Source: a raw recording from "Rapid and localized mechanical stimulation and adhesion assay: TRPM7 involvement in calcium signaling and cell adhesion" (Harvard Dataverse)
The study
The authors vibrate a soft gel beside human umbilical vein endothelial cells (HUVECs) with a glass probe and record intracellular calcium. One series varies gel coating, and so adhesion; another compares TRPM7 siRNA with non-targeting siRNA.

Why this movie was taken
It is one of many single-field recordings made to compare conditions. The file label FN is read as low fibronectin: 20 kPa polyacrylamide with 5% of the normal fibronectin, no crosslinker, no siRNA. Left: DIC. Right: same field, YPet/ECFP ratio of the Cameleon calcium sensor (higher = more calcium; log scale: blue 1.5 or less, cyan 2.0, green 2.7, yellow 3.7, red 5 or more). Brightness follows sensor fluorescence; colour in dim areas is unreliable. 40x widefield, 37 °C; pixel size about 0.4 µm, inferred. There are 23 unevenly spaced frames: frames 1-8 every 30 s (0-210 s), then 298, 303, then every 10 s to 403, then 433, 463 and 493 s. The stimulus falls in the unfilmed gap between frames 8 and 9. Per the paper, the probe is set 6 µm from the cell edge, vibrated briefly at about 207 Hz and lifted; its position here is not logged. No bleach or drift correction.

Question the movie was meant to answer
Does the calcium ratio differ before and after the stimulus and, if so, when, where and for how long?

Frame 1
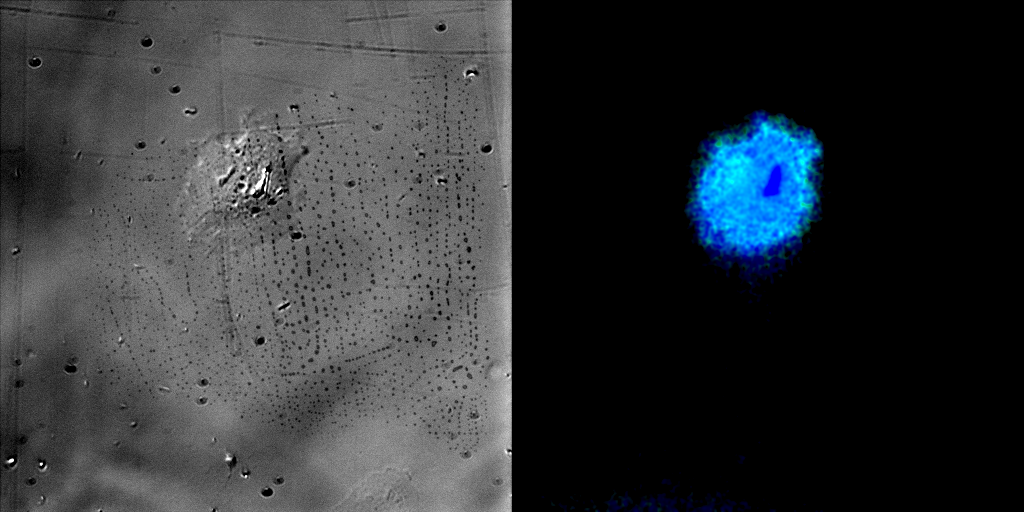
This is a single human endothelial cell on a soft gel carrying only 5% of the usual fibronectin, so its integrins have few ligands through which to grip the substrate. Endothelial cells keep cytosolic calcium low by pumping it out across the plasma membrane and into the ER. Force passing through adhesions and the cytoskeleton can open mechanosensitive channels, and the influx may be amplified by release from stores. The study tests TRPM7 as one such channel. Here, a vibration of the gel beside the cell will ask whether sparse adhesion still transmits enough force to raise calcium.

The cell is unstimulated and near rest: the Cameleon ratio is low, roughly 1.7 to 2, across most of the cell body, with no focal hotspot or wave. In DIC it is compact, about 50 µm across, with a thick granular centre and a thin margin that spreads into one short, flat lobe but no long protrusions, consistent with limited spreading on little fibronectin. The patch of lowest ratio coincides with the refractile, thick centre. It looks flat only because it lies at or below the bottom of the ratio scale (1.5); detector saturation or aggregated sensor there is more likely than a calcium-poor compartment. The mottled higher values at the thin edge come from dim signal and are not evidence of local influx.

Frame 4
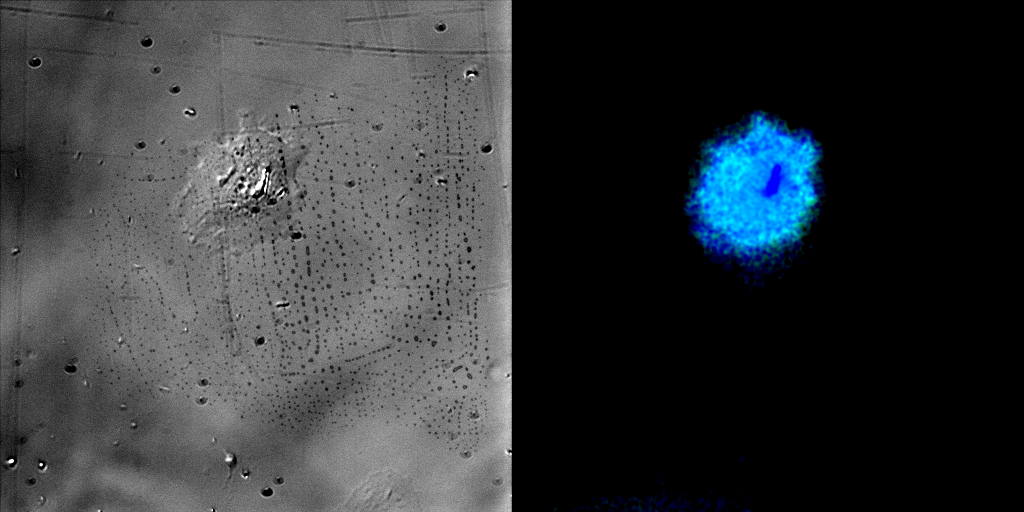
The endothelial cell is holding cytosolic calcium at its resting level, as expected when pumps and leak are balanced and nothing is pulling on the gel. The Cameleon ratio stays near 1.7 to 2 throughout the cell body. The small patches of higher ratio change from frame to frame without spreading or persisting, so there is no spontaneous oscillation or wave at this sampling, although a brief spike between frames could be missed. By the acquisition schedule this is the fourth frame, about 90 s rather than the labelled 67 s, still well before the stimulus.

The thin margin is probably remodelling slightly: in DIC its outline shifts and looks sharper on the side away from the thick centre, though focus could contribute. No calcium change accompanies this. The lowest-ratio patch has narrowed while the cell's median ratio has risen by only about 0.02. Its border just marks where the ratio crosses the bottom of the scale, so such small fluctuations, or slow bleaching, can move it without a calcium change.

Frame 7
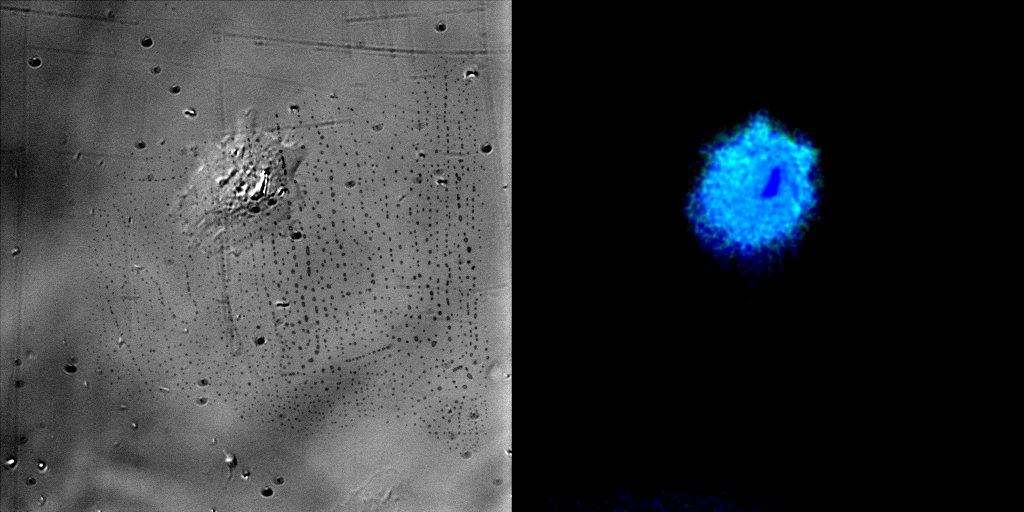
The endothelial cell still holds its calcium at the resting set point, with influx and leak matched by extrusion and ER uptake. The Cameleon ratio stays near 1.7 to 2 across the body, and no rise starts at one edge or travels inward. The slightly higher areas beside the thick centre only flicker between frames. By the acquisition schedule this is frame 7, about 180 s, so the stimulus has still not been given and the baseline is steady enough to compare with what follows. The lowest-ratio patch has widened again as the ratio of the whole cell slipped by about 0.03, so its border is following small fluctuations across the bottom of the scale.

One stretch of margin lets go before any stimulus. Beside the flat lobe, the edge draws in by about 2 µm between 150 and 180 s and leaves short, fine strands on the gel, probably retraction fibres, while the lobe itself and the rest of the outline stay in place. Ordinary actomyosin tension is probably already enough to slip some sparse adhesions. No calcium rise accompanies it at this sampling, so some retraction here belongs to the resting state.

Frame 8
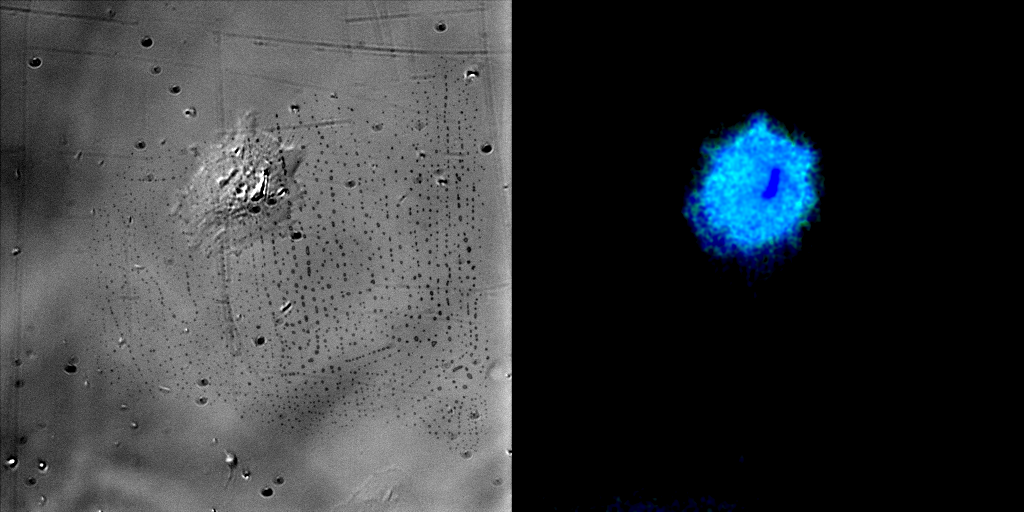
The endothelial cell is still holding its calcium at rest, with no sign of the balance between influx and removal being disturbed. The Cameleon ratio remains about 1.7 to 2 across the cell body, and the slight differences from the previous frame are no larger than the earlier flicker and have no direction of spread. By the acquisition schedule this is frame 8, about 210 s, the last view before the unfilmed stimulus. Eight low, steady samples, whose median varies by only about 0.03, make this a usable baseline: a clear, sustained rise in frame 9 would be hard to blame on spontaneous activity or drift, although a transient that ended within the gap would be missed.

The margin beside the flat lobe creeps in by about another 1 µm and its short strands remain, so slow local retraction continues without a calcium change. The lobe and the rest of the outline hold. The granules and refractile structures in the thick centre have shifted a little, probably through ordinary organelle movement or a small focus change.

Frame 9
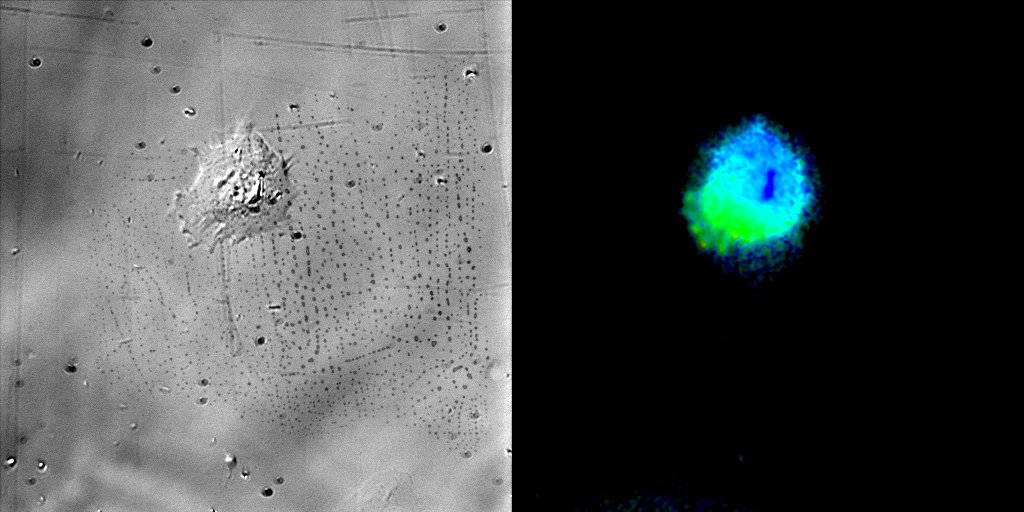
The cell now has raised calcium on one side, so the balance between influx and removal has been broken locally. By the acquisition schedule this is frame 9, at about 298 s rather than 179 s, and the first view after the stimulus. The Cameleon ratio has climbed to about 2.7, with small higher spots at the rim, in the broad thin region away from the thick centre. It grades through about 2 across the middle to baseline at the opposite end: the nearest third of the cell is up by about 0.6, the farthest by only 0.03. The rise includes well-lit cytoplasm and far exceeds the earlier flicker, so dim-edge noise cannot explain it.

A gradient this steep probably means calcium is still entering or being released there, or began recently, since diffusion would tend to flatten it. In normally attached HUVECs, vibration usually raises calcium across the whole cell, through entry followed by IP3-driven ER release; blocking that release, or contractility, leaves mainly local responses near the probe [PMC3203865]. This one-sided rise is therefore probably entry with little amplification, on the side that may have faced the probe, but neither probe position nor channel is shown.

The cell has also retracted during the gap. The flat lobe is gone, leaving fine strands, and its edge lies about 6-8 µm further in, in both DIC and sensor fluorescence, so refocusing alone cannot explain it. It lies on a different side from the calcium rise. Calcium-triggered contraction, direct pull from the vibrated gel, or the slow slipping already under way could each be responsible.

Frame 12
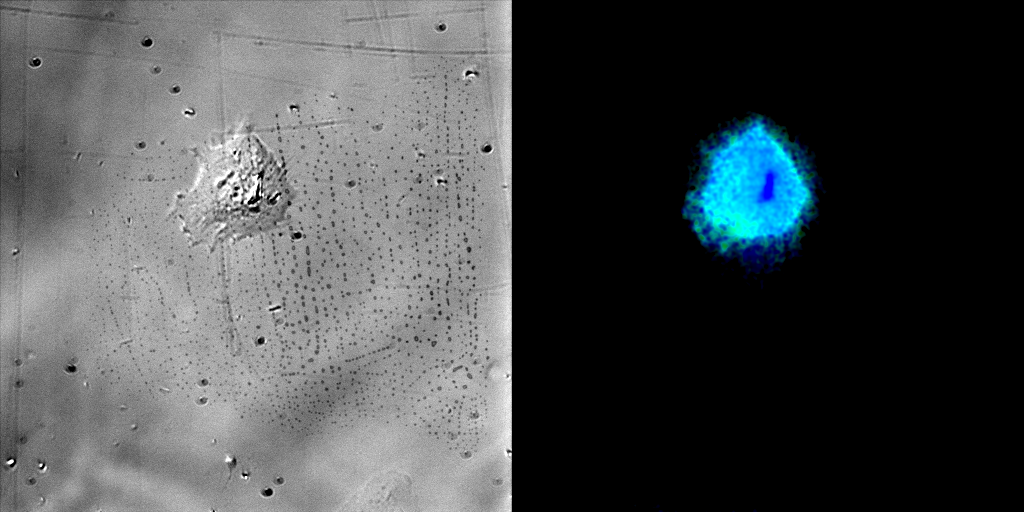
The cell is clearing its calcium quickly, so the response is a brief local transient rather than a sustained rise. By the acquisition schedule, this interval runs from about 298 to 323 s. On the responding side, the Cameleon ratio drops from about 2.7 to near 2.3 within the first 5 s, then more slowly to about 2.0-2.1, leaving a faint remnant near that margin. The opposite end stays at its baseline of about 1.8 throughout, so little calcium reaches it; most was removed on the way, presumably by plasma-membrane and ER pumps. No wave crosses the cell, which argues against strong regenerative store release in this period.

The early fall suggests that influx had stopped or fallen below removal by about 298 s, so my idea of ongoing entry now looks less likely; the true peak may lie in the gap. The flank that lost its lobe is already straight and draws in by roughly another 2-3 µm, while the corner on the responding side holds. Calcium-triggered actomyosin contraction could contribute, but the movement is away from the calcium rise. The narrow higher-ratio rim along the straightened edge may reflect channel misregistration there.

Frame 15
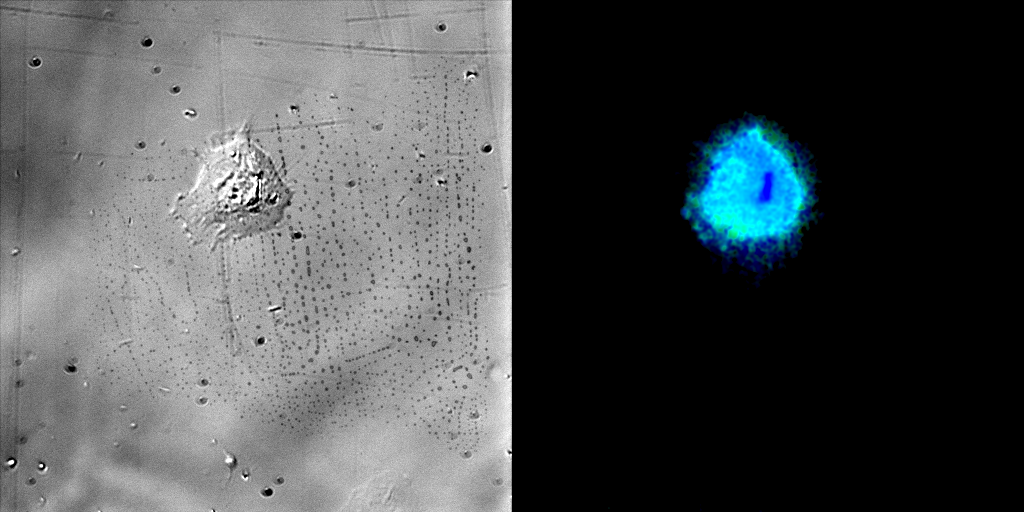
The cell's rapid recovery has given way to a low plateau, with calcium near rest but not quite flat. By the acquisition schedule this interval runs from about 323 to 353 s. The Cameleon ratio on the side that responded first stays at about 2.0, roughly 0.15 above the opposite end. Slow removal of the last calcium, a little continued leak through the same region, or local sensor and focus effects could hold it there. A shallow dip at 333 s recovers 10 s later, but the far end of the cell shares it, so it is more likely a whole-image fluctuation than a second release or entry. No wave develops.

The margin is still drawing in: in DIC the flanks around the thin tip and the straightened side pull inward by about 1-2 µm while nearby debris stays put, leaving a thin tip and an anchored corner. Actomyosin tension acting on weak, sparse adhesions probably explains this, and it continues after most of the calcium has been cleared.

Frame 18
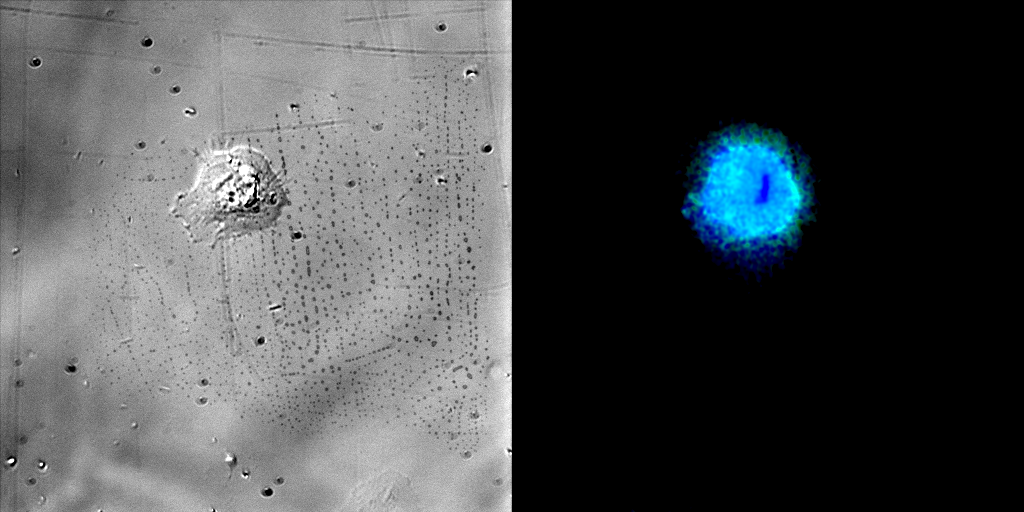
The cell loses its hold at the thin tip, and that side snaps inward while calcium settles close to rest. By the acquisition schedule, this interval runs from about 353 to 383 s. The tip is still pointed at 363 s, but by 373 s it has collapsed by some 3-4 µm into a rounded edge, with fine strands, probably retraction fibres, left on the gel. The opposite corner stays anchored. Sustained actomyosin tension probably broke a few sparse fibronectin adhesions, and the abruptness favours detachment over gradual contraction.

At 373 s, a small patch at the newly collapsed edge reaches a Cameleon ratio of about 2.3-2.5, then is gone 10 s later. Release of tension or membrane stretch might briefly admit calcium, but an edge moving between channel exposures could produce the same patch. It does not spread. Elsewhere the ratio falls to about 1.8-2.0 and the side-to-side difference nearly disappears, so the first response has essentially ended.

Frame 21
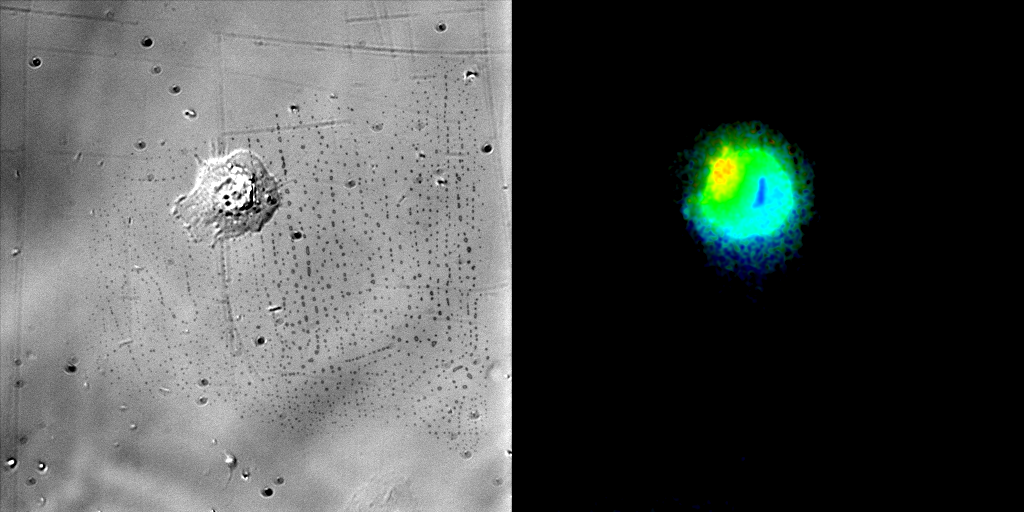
The endothelial cell fires a second calcium rise, larger than the first one recorded after the stimulus, and from a different flank. By the acquisition schedule this interval runs from about 383 to 433 s. The Cameleon ratio eases to about 1.8-1.9 by 403 s, then reaches about 4 at 433 s. The first rise was centred on one side of the anchored corner; this one is centred on the other, about 20 µm away, next to the margin where retraction fibres still tether the cell. It grades through about 2.7 to just above 2 at the far side, so even the farthest third is raised, unlike in the first rise.

The gradient suggests a local source, with calcium spreading inward as pumps remove it, though one frame cannot show a travelling wave. The broader reach would fit more entry or some store release. No second vibration is recorded. Tension concentrated on the remaining adhesions and fibres may have opened stretch-sensitive channels, but the flank at the focus does not visibly move, and a spontaneous event is also possible. The margin opposite the anchored corner keeps drawing in, by about 1 µm between 403 and 433 s, and its order relative to the calcium rise is unresolved.

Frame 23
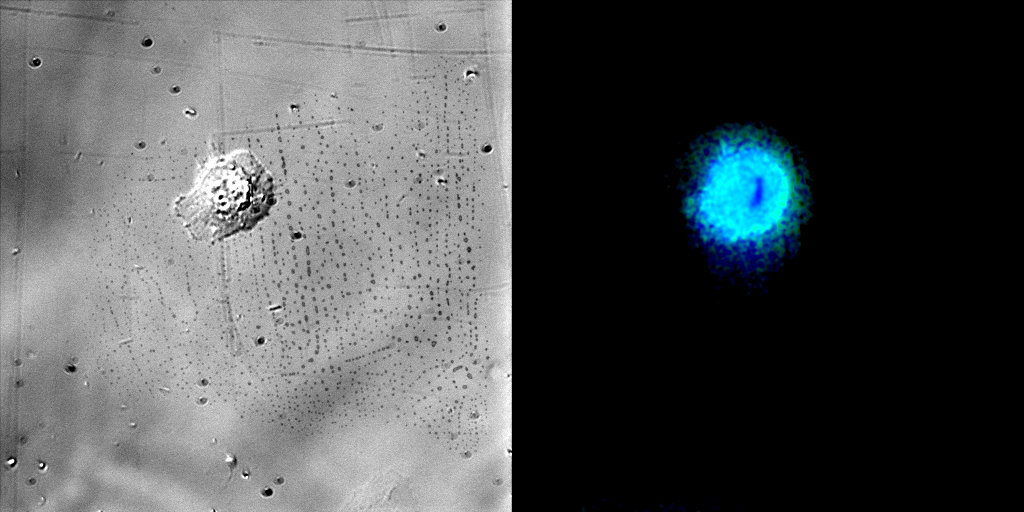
The endothelial cell has cleared most of its second calcium rise within one 30 s sampling step. By the acquisition schedule, this interval runs from 433 to 493 s. At the flank where it was centred, the Cameleon ratio falls from about 4 to just above 2 by 463 s, and at 493 s the body is nearly uniform. It has not fully returned to rest: the median is about 1.94, roughly 0.1 above both the 403 s level and the baseline, across the whole cell. The main rise was absent at 403 s, so it lasted under 60 s, with a shallow tail. Pumping is still effective, which argues against gross membrane damage, while the tail could be slow final removal, a small continuing leak or a change in cell thickness. The source must have largely shut off, but neither its identity nor the true peak was captured.

The margin opposite the anchored corner draws in by about 3 µm over the minute, about half of it after 463 s, while the corner holds. This probably reflects continuing actomyosin tension or more adhesions slipping. It proceeds at a similar pace as calcium falls and after it has mostly cleared, so retraction does not follow the calcium level closely and is a weak candidate for having triggered the rise by itself.

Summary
A resting endothelial cell keeps cytosolic calcium low by balancing influx against pumping. Force through its adhesions can upset that balance by opening channels. By the acquisition schedule, this cell held a Cameleon ratio of about 1.7-2 from 0 to 210 s. At 298 s, the first view after the unfilmed vibration, the ratio was about 2.7 on the thin side away from the granular centre and graded to baseline opposite. It fell to about 2.3 by 303 s and 2.0-2.1 by 323 s, so removal already outpaced entry. It then stayed near rest until 403 s, apart from a brief patch at 373 s. A larger rise, to about 4, appeared at 433 s on a different flank, about 20 µm from the first, and was mostly cleared by 463 s.

The cell's shape did not recover. A little local retraction was already under way before the stimulus, at 180-210 s. During the unfilmed gap the cell lost a flat lobe, whose edge drew in by about 6-8 µm. The margin kept drawing in from 298 s, a tip collapsed between 363 and 373 s leaving probable retraction fibres, and the cell ended smaller and rounder with one corner still anchored. Actomyosin tension on sparse adhesions is the likely cause.

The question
Partly answered. The ratio does differ after the stimulus: frames 1-8 (0-210 s) are low and steady, and frame 9 (298 s) is clearly raised on one side, by about 0.6 in the nearest third of the cell and almost nothing in the farthest. Frames 10-12 (303-323 s) show most of it clearing within about 25 s. Its onset, peak and full duration fall in the gap. A second, larger rise centred elsewhere appears only in frame 21 (433 s), is absent at 403 s and mostly gone at 463 s, so its main part lasted under 60 s. At the end the whole body is still about 0.1 above baseline.

Three other recordings at this coating also rise in the first frames after their gaps, and one cell on an uncoated gel does not, which supports a stimulus response. Without a sham-stimulated cell or a logged probe position, this movie still cannot prove cause or show whether the responding side faced the probe. The first rise resembles the mainly local responses seen in well-attached HUVECs when store release or contractility is blocked [PMC3203865], but TRPM7's role and the effect of fibronectin are not tested here.

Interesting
1. The second rise is larger, reaches further and starts from a different flank, beside tethering retraction fibres. Another cell at this coating did something similar: about 160 s after its first post-stimulus view, a second rise appeared on the opposite side of the cell from the first. That argues against one sensitized site firing twice and leaves a delayed response, a shift of load to other adhesions, or spontaneous activity. I am confident of the rise but unsure of its cause. Sampling every second, with sham-stimulated cells, calcium-free medium or store depletion, would separate delayed response, spontaneous activity, entry and release.

2. Retraction starts before the stimulus, is strongest somewhere in the gap, and continues to 493 s whether calcium is high, falling or near rest. A brief signal may boost a contraction that Rho kinase sustains, the vibration itself may break adhesions, or weak adhesions may simply keep failing. The retraction is clear, the mechanism a guess. Traction microscopy with labelled paxillin, with and without blebbistatin or a Rho kinase inhibitor, would test this.

3. A small patch reached about 2.3-2.5 at 373 s where the tip had just collapsed. Detachment might briefly open membrane channels, but edge movement between channel exposures could mimic this, so confidence is low. Simultaneous two-channel imaging, a calcium-insensitive sensor and laser-cutting of single adhesions would test it.

